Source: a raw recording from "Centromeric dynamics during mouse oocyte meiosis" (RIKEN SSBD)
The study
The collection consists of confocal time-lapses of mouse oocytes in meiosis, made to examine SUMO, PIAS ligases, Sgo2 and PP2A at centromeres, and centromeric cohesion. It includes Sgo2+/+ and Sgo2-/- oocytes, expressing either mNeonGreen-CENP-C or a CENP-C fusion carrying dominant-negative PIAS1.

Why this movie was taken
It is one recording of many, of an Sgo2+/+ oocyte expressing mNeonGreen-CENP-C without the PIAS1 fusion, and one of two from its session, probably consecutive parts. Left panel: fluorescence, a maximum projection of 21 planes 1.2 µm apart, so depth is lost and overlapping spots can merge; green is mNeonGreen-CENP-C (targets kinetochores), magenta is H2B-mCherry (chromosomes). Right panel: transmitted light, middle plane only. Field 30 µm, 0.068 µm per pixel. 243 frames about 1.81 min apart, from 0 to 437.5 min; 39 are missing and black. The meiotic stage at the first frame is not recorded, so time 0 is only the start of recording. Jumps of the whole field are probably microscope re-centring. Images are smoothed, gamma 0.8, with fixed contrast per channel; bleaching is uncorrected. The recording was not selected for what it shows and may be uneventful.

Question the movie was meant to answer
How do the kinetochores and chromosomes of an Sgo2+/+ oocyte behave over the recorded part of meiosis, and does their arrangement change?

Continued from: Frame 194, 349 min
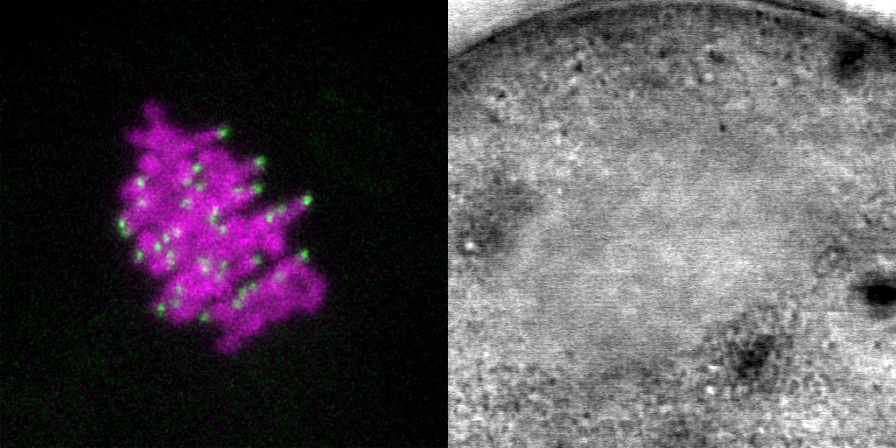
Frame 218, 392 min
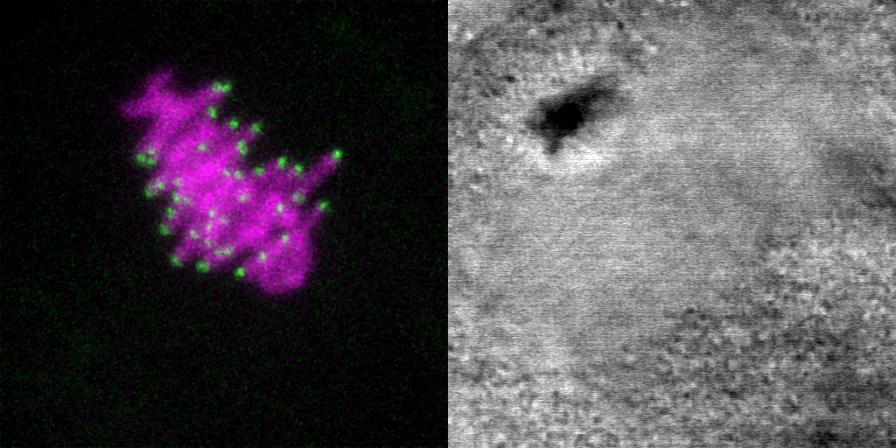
The oocyte remains before anaphase I, and its bivalents draw back into a narrow, well-ordered plate, about as narrow as the side view at 338 min and not narrower than the one near 275. Central CENP-C spots thin out after about 376 min, and by 392 min most kinetochores line two opposite edges. Most of the plate now spans about 7-9 µm pole to pole, against roughly 9-10 µm at 349 min, while its length holds near 17 µm. Balanced kinetochore pull and arm pushing may have improved alignment, but a disc returning closer to edge-on would give the same change, and order of this kind has come and gone before. Shifting granule clumps suggest that the cytoplasm keeps moving around the spindle.

Single bivalents still move. One CENP-C-capped arm protrudes further by 378 min and stays out, consistent with sustained poleward tension. The end lane reopens by 385 min, then closes as its neighbour's bare prong disappears into a lobe. Some tips carry spots about 0.6 µm apart, possibly resolved sister kinetochores or overlapping neighbours. Chromatin still bridges both edges, so homologs have not parted.

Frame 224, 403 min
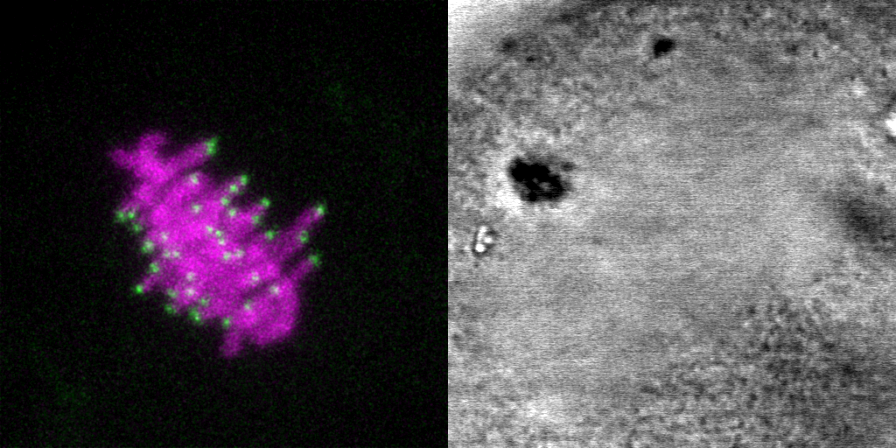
The oocyte remains before anaphase I, and its bivalents keep shuffling inside a plate that still spans about 8-10 µm between its kinetochore-lined edges. The step in one of those edges at 394 min fills in as neighbouring kinetochores shift. By 403 min CENP-C-capped rods and lanes stand out there, probably through local balancing of pull and arm pushing. More CENP-C spots also lie over the chromatin, so the order at 392 min is not fully kept in this view; slight tilt is likely.

Beside the longest arm, a kinetochore gains on its tip and falls back, from about 2.6 µm at 394 min to 1.5 at 398 and 2.2 at 403. By then it caps its own rod, so it belongs to a neighbouring bivalent whose pull probably fluctuates, not to a separated sister. At one end a bare prong re-emerges, showing that its loss by 392 min was temporary.

Plate and granule clump shift together, so this is oocyte or field movement rather than spindle migration. Homologs have not parted.

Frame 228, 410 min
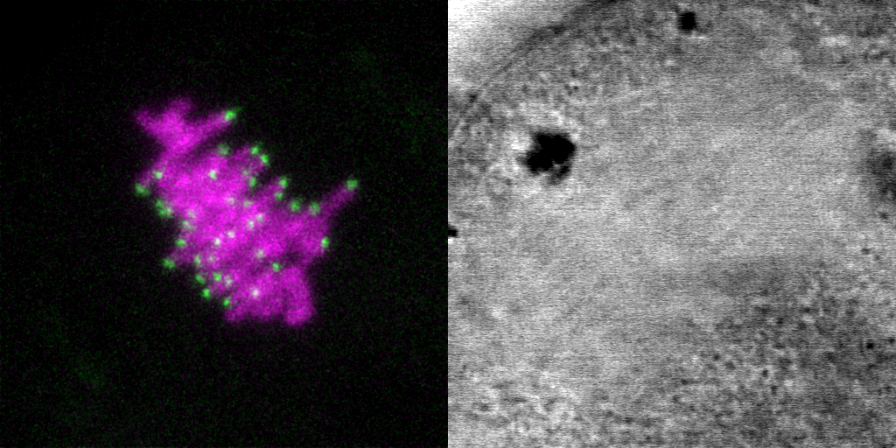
The oocyte remains before anaphase I. Its bivalents change neighbours mainly at one end of a plate that keeps its overall tilt and kinetochore-lined edges, which suggests that kinetochore pull fluctuates bivalent by bivalent.

The kinetochore beside the longest arm drops from about 2.2 to 3 µm behind that arm's tip by 405 min and stays there. By 410 min the next CENP-C-capped arm has also fallen back by about 1 µm, and the lane between them has filled with chromatin. These arms probably lost some poleward pull or swung sideways into overlap. At that end, the bare prong merges into the mass while the rounded lobe narrows into another bare arm, probably distal arms shifting.

At the other end, a kinetochore beside the forked bivalent advances nearly 1 µm to the plate edge by 410 min. CENP-C spots at opposite ends of the forked bivalent stay about 7.7 µm apart, as steady tension on intact homologs predicts, if they belong to one bivalent. Homologs have not parted.

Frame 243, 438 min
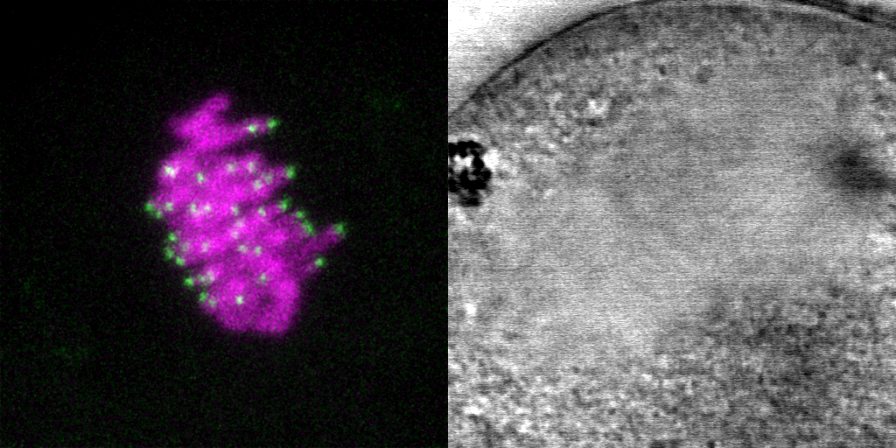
The oocyte ends the recording before anaphase I, its bivalents still shuffling within a plate that turns by roughly 15° after 419 min. CENP-C-capped rods and lanes turn with the plate, so the spindle has probably turned as a unit. In projection, the plate's centre stays about 14 µm from the nearest visible cell edge and its nearest chromosome about 5-7 µm, with no clear approach to the cortex over this interval.

The kinetochore beside the longest arm does not stay behind: it closes to about 1 µm by 416 min, holds there until 427, and the gap then alternates between roughly 1 and 2 µm through 438, probably from fluctuating pull.

A second CENP-C spot repeatedly separates 0.8-1.6 µm from the forked chromosome's tip, on what looks like its own rod at 419 min. The fork is therefore perhaps two overlapping bivalents, not one as earlier notes assumed. At the other end, bare arms part at 428 min and then close into a rounded lobe.

Homologs never part in over seven hours, so protection of centromeric cohesion goes untested here, and with an unknown starting stage, this cannot be called arrest.

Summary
In meiosis I, spindle microtubules pull the paired kinetochores of each homolog toward opposite poles, while arm cohesion beyond crossovers resists and chromosome arms are probably pushed outward. This oocyte appears to stay in that state, late prometaphase or metaphase I, for over seven hours. CENP-C-capped bivalents already form a broad plate at 0 min. They loosen and pack repeatedly: order seen at 119 min is lost by 137 min and returns at 172-175 min.

The spindle, or the whole oocyte, then probably tips: bivalents form a rosette with paired CENP-C spots at 233 min, the pairs spread in one turning direction by 244 min, and a side view returns by 275-280 min. Neighbouring bivalents part sideways at 311-338 min and close up again. A narrow, ordered plate, mostly 7-9 µm pole to pole, is back at 392 min, but plates at least as narrow were seen near 50-65, 119, 275 and 338 min, so there is no lasting compaction. Individual kinetochores still advance and fall back until 438 min, and the homologs never separate.

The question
The movie answers partly. Its arrangement changes repeatedly, but without a lasting change of stage. CENP-C spots line both plate edges at 0, 175, 280, 392 and 438 min, and at 233-244 min most spots share one paired offset that turns and lengthens together, which supports bi-orientation of many bivalents. Single bivalents keep shifting, and alignment improves only transiently.

Much of the apparent reshaping at 137-280 min probably comes from tilt in the projection, so true misalignment cannot be measured. No anaphase I is seen: the chromosome mass never exceeds about 19 µm, whereas in two other Sgo2+/+ oocytes of the same session it stretches to 27-30 µm as homologs part. Sgo2's protection of centromeric cohesion is therefore not tested. Without a known starting stage or a matched Sgo2-/- or PIAS1-fusion comparison, no behaviour can be assigned to Sgo2.

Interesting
1. The oocyte keeps a plate for 437 min without anaphase or clear approach to the cortex, ending with the plate's centre about 14 µm, and its nearest chromosome about 5-7 µm, from the nearest visible edge. The two Sgo2+/+ oocytes of the same session, with the same fusion, enter anaphase I about 316 and 412 min into their recordings. Expression and illumination of this kind therefore do not always block division. This oocyte may simply have started later, or checkpoint signalling may delay it. Confidence in a delay is low. Timing from nuclear envelope breakdown, Mad2 imaging, checkpoint inhibition and low-light controls would test it.

2. The plate repeatedly changes orientation, sometimes with nearby granules. The oocyte may roll, or cytoplasmic actin flow may turn the spindle. Reorientation is likely, but its cause is uncertain. Labelled spindle poles and cortex in 3D, with actin inhibition, would separate these.

3. Arms lacking CENP-C fork and merge at the plate ends, while a neighbouring kinetochore gap holds near 1 µm from 416 to 427 min and then alternates between about 1 and 2 µm. Arm pushing and fluctuating pull may act bivalent by bivalent. Confidence is moderate for the movements, low for the forces. Faster 3D tracking with labelled microtubules and Kid (Kif22) depletion would test this.

